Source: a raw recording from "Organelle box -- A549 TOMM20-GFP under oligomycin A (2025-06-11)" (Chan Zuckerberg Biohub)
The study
Live A549 human lung adenocarcinoma cells, endogenously GFP-tagged at TOMM20 (mitochondrial outer membrane), were given oligomycin A (0.5 or 5 µM), which blocks mitochondrial ATP synthase, or the vehicle DMSO, and imaged in 3D on a spinning-disk confocal from about 3 h or about 21 h after treatment. Nine fields were filmed per condition, one well each; fields of one well may overlap and are not independent replicates.

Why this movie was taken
It is one field of the 5 µM, 3 h condition, in uninfected cells; it was not chosen for what it shows and may be uneventful. Top left: TOMM20-GFP, maximum projection, which may not span the whole cell depth. Top right: brightfield, one plane. Bottom left: nuclear stain. Bottom right: merge, GFP green, nuclei magenta. There are only 3 frames, at 3, 4 and 5 h after treatment, so cells can move, divide or detach unseen between them. Scale 0.349 µm per pixel. Fluorescence is shown at gamma 0.7 with fixed contrast; the brightest parts can saturate. Bleaching, drift and focus are uncorrected.

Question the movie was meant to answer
Do the mitochondrial marker, the nuclei or the cells' shape change between 3 and 5 h after 5 µM oligomycin A, and if so, how?

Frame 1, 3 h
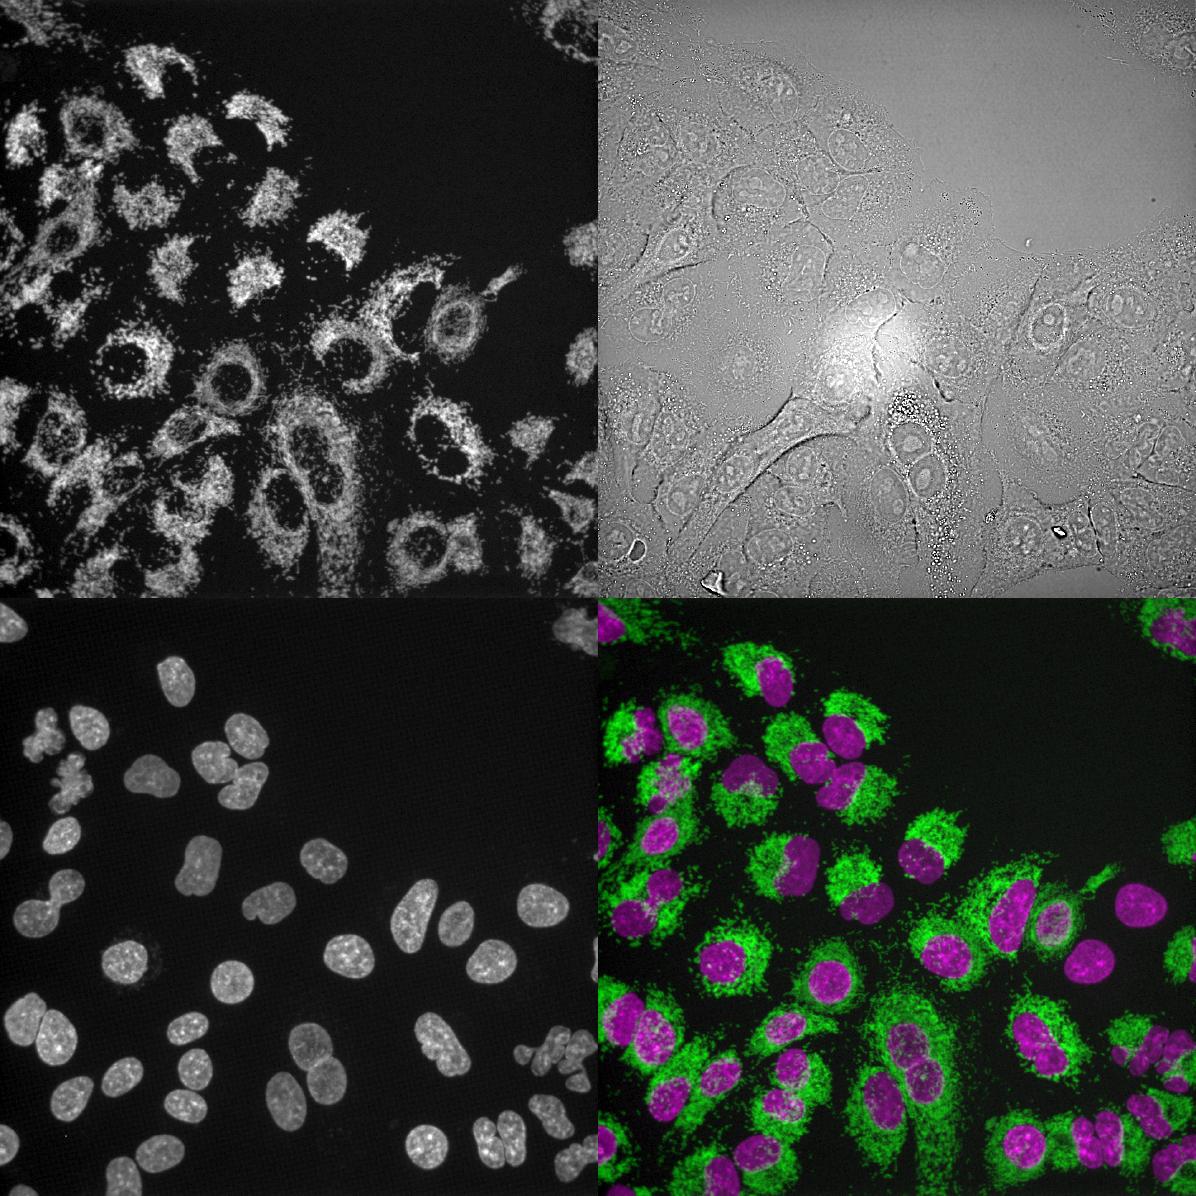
These A549 lung carcinoma cells form a loose sheet bordering cell-free space. Their mitochondria normally pump protons across the inner membrane and make ATP as protons return through ATP synthase, while motors, fusion and fission shape the network. Oligomycin A blocks that return path, which in human fibroblasts raises membrane potential and leaves only leak respiration (PMC11089353); cells must then lean on glycolysis. TOMM20-GFP marks the outer-membrane import receptor, so it reports where mitochondria are and their form, not their potential or ATP output.

Three hours into treatment, the cells remain attached and broadly spread, with thin margins in brightfield and no widespread rounding or blebbing. Their mitochondria crowd around the nucleus, as rings in some cells and one-sided caps in others, with short rods and dots scattered outward; only a few cells, such as the large binucleate one, keep finer threads. Cells in a vehicle field at the same hour still have long, branching tubules, so this population looks fragmented by comparison. That fits oligomycin, which alone fragments fibroblast mitochondria by about 6 h (PMC11089353), but with one well per condition it remains an association. The perinuclear rings and caps, and the lobed or paired nuclei, also occur in vehicle cells and are probably ordinary A549 variability. Two nuclei toward the right lack surrounding GFP, so those cells probably express little or no tagged TOMM20.

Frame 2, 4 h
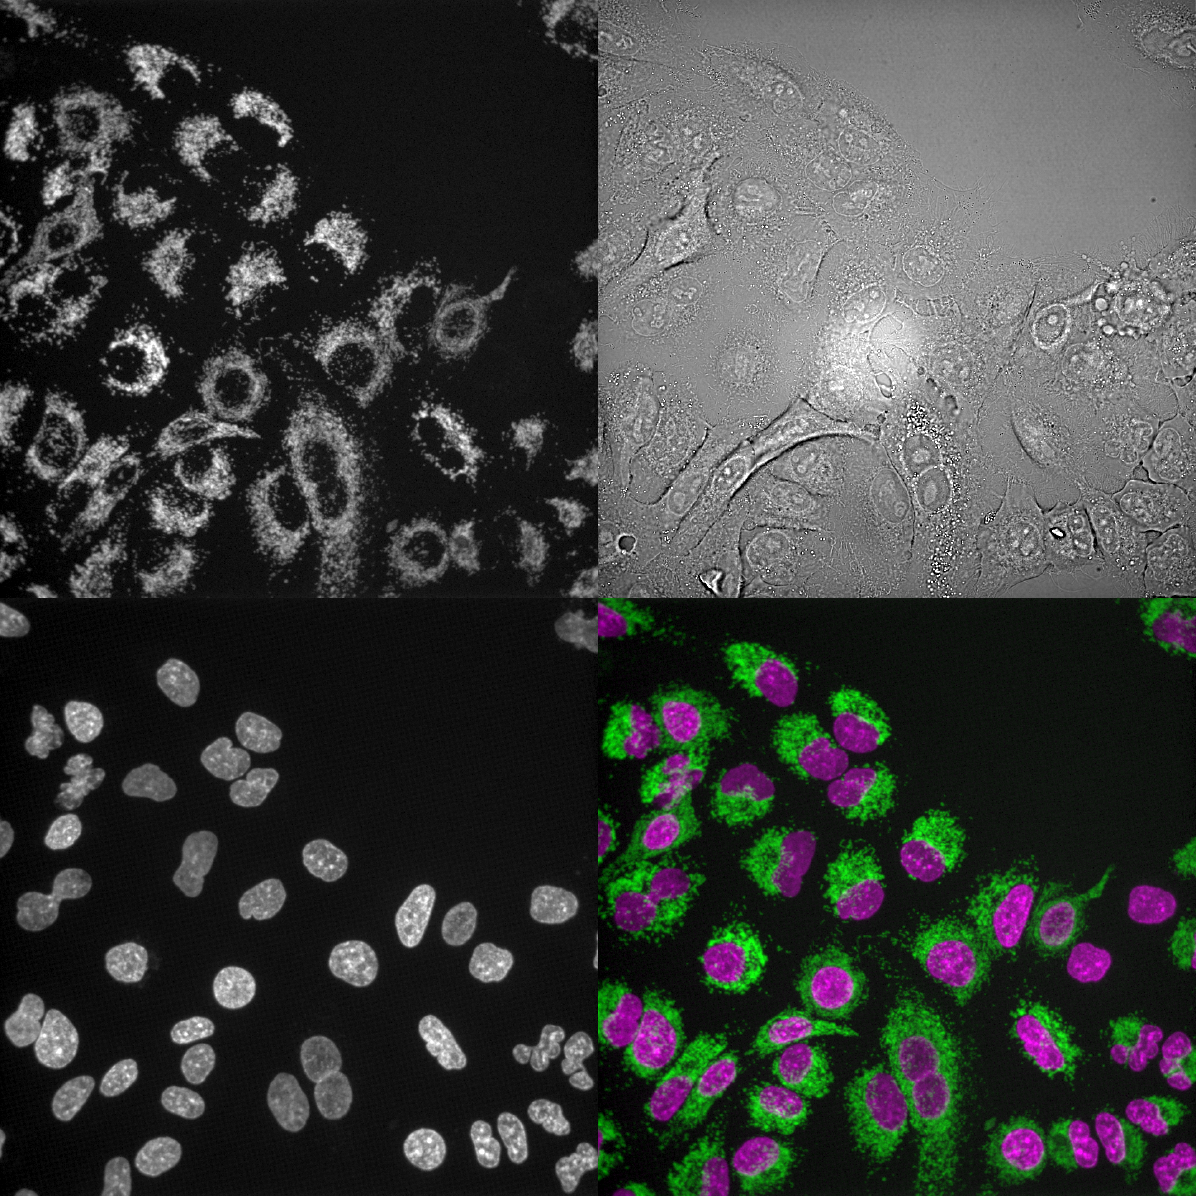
Most cells stay attached and spread through the fourth hour, but a few change shape. The clearest is one of the two cells lacking TOMM20-GFP. Smooth at 3 h, it has drawn in its margin and now carries a cluster of round blebs around its nucleus. A second, overlapping view of this same cell at the same nominal hour shows far fewer of them, so they form or retract within the hour, as membrane blebs do when they lift off a contracting actin cortex, rather than being stable vacuoles. Its nucleus is only slightly smaller and neither condensed nor fragmented, so apoptosis is not shown, and its mitochondria cannot be read. The other unlabelled cell's nucleus is smaller and more angular.

Elsewhere, several cells narrow into spindles with sharper edges, probably by actomyosin contraction or ordinary migration. In them the mitochondria follow the cell body: one cell draws its organelles into a slim tapering process, and another tightens them along a narrower nucleus.

In most other cells, mitochondria keep their perinuclear caps and rings, but the scattered outlying rods become fewer and shorter and the area they occupy falls by about 14%. TOMM20-GFP per cell is about 17% dimmer. Vehicle cells lose at least as much signal and also break long tubules into rods over this hour, so imaging itself probably contributes and the trend cannot be credited to oligomycin. The lobed nuclei persist, and nuclear area falls only about 6%, against no change in vehicle.

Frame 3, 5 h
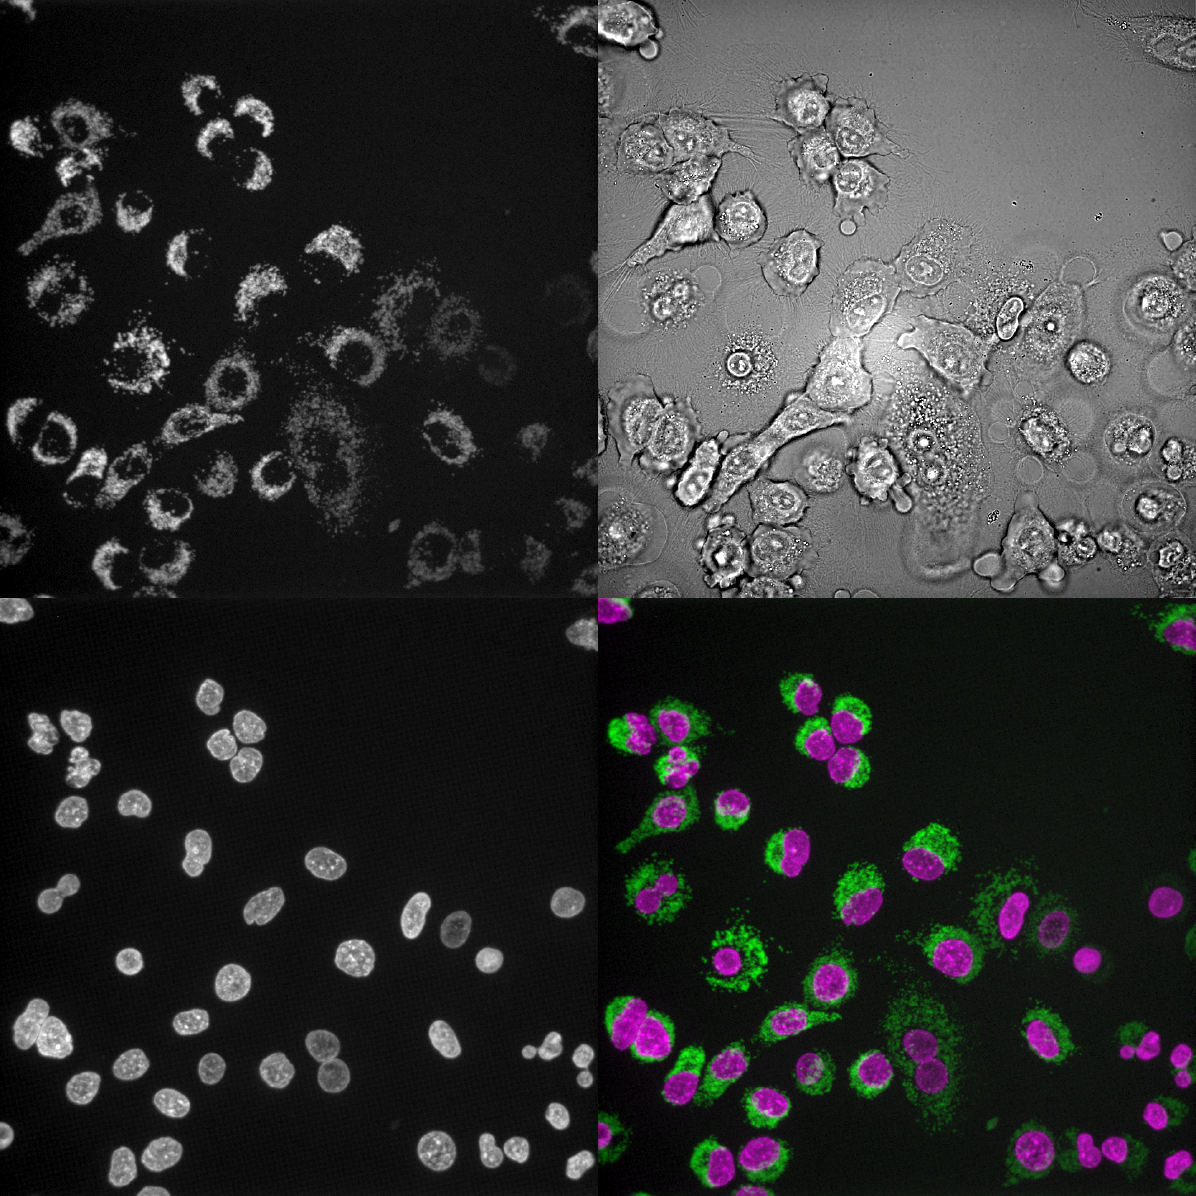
Between 4 and 5 h the cells go from mostly spread to widespread injury, and they fail in two ways. Some contract: the four cells at the sheet's upper edge round up, leave thin retraction fibres, and pack still-bright mitochondria into tight crescents against smaller nuclei. Vehicle cells at the same hour also contract and leave fibres, so this response is not specific to oligomycin and probably reflects stress from repeated imaging or the dye.

Others, mainly toward the right and lower right but also some at left, carry clear balloon-like blebs around granular bodies, suggesting that the membrane has lifted off a failing cortex and water has entered. Vehicle and low-dose cells show no such crowd of clear balloons, whereas other fields of this well do. This resembles oncotic injury, in which sodium influx swells the cell (PMC3513597), though no dye tests membrane rupture. ATP shortage, perhaps because glycolysis did not cover demand, is a plausible reason that stressed cells here balloon instead of only contracting.

Tracked nuclei shrink by about a third, against about 18% in vehicle. Small nuclear globules at lower right come from already lobed nuclei, so they do not establish apoptotic fragmentation. One cell's mitochondria coarsen into clumps standing away from its shrunken nucleus. The large binucleate cell raises a broad dome at one end and its nucleoli become single bright spheres.

TOMM20-GFP falls in vehicle about as much overall. The steepest losses, to about a quarter, are in the binucleate cell and many right-hand cells. Most of those right-hand cells lie where a neighbouring field was also imaged, so a double light dose could explain much of their extra dimming and shrinkage.

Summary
A549 mitochondria normally make ATP through ATP synthase, which oligomycin A blocks; survival then depends largely on glycolysis. TOMM20-GFP reports outer-membrane position and form, not ATP or potential. At 3 h the cells were attached and spread, with mitochondria in perinuclear rings and caps plus scattered short rods and dots, where vehicle cells still had long tubules. By 4 h most cells looked similar, but some had narrowed, outlying mitochondria had thinned out, and one cell without visible TOMM20-GFP was covered in short-lived blebs. By 5 h injury was widespread. Cells at the upper edge had contracted, leaving retraction fibres and packing bright mitochondria into crescents against smaller nuclei. Many other cells, mostly on the right and lower right, carried clear balloons around granular bodies. Contraction also occurs in vehicle cells over these hours; crowded ballooning does not. This fits imaging or dye stress that oligomycin-treated cells survive poorly, with loss of cortical and volume control, but membrane rupture and ATP were not measured, and one-hour gaps hide the order of events.

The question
Yes, all three features change, mostly between the 4 and 5 h frames, but only part of the change is distinctive. Cells contract or balloon; tracked nuclei lose about a third of their area, against about 18% in one vehicle field and 15% at 0.5 µM; mitochondria condense into crescents, and total TOMM20-GFP falls by about 60%. Vehicle loses about 57% of its GFP, so overall dimming is not an oligomycin effect, and the extra dimming at right largely coincides with ground imaged twice. What sets this field apart from vehicle is fragmented mitochondria already at 3 h, stronger nuclear shrinkage and ballooning at 5 h, repeated in two other fields of the well, one of them overlapping. One well per condition leaves well effects open. A 5 µM field followed from 21 h keeps its nuclear area, has longer mitochondria and shows few balloons, so the drug alone need not cause this collapse.

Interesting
First, cells in the same field fail differently: some contract with bright mitochondria, others balloon. Contraction needs ATP, so they may differ in glycolytic reserve, or contraction may simply be an earlier stage; light dose may also matter, though ballooning is not confined to the known overlap. The difference is clear, its cause uncertain. Oligomycin and vehicle wells imaged once only, or with an ATP sensor and a membrane-impermeant dye, would test this.

Second, the large binucleate cell loses mitochondrial signal, its nuclei shrink, its nucleoli round into single spheres and one end rises as a broad dome. It is probably swelling rather than staying spread, and the nucleolar change hints at nuclear stress. I am moderately sure of the pattern, not the mechanism; a nucleolar marker and a volume dye would help.

Third, the two cells without mitochondrial GFP gain a faint haze in that channel by 5 h, around but not over the nucleus. Similar cells in the 21 h field gain it without ballooning, so it does not require that injury. Autofluorescence rising with light exposure is a good candidate, and the spared nucleus argues against nuclear-dye spillover. Confidence is moderate; untagged cells imaged with and without nuclear stain would test it.

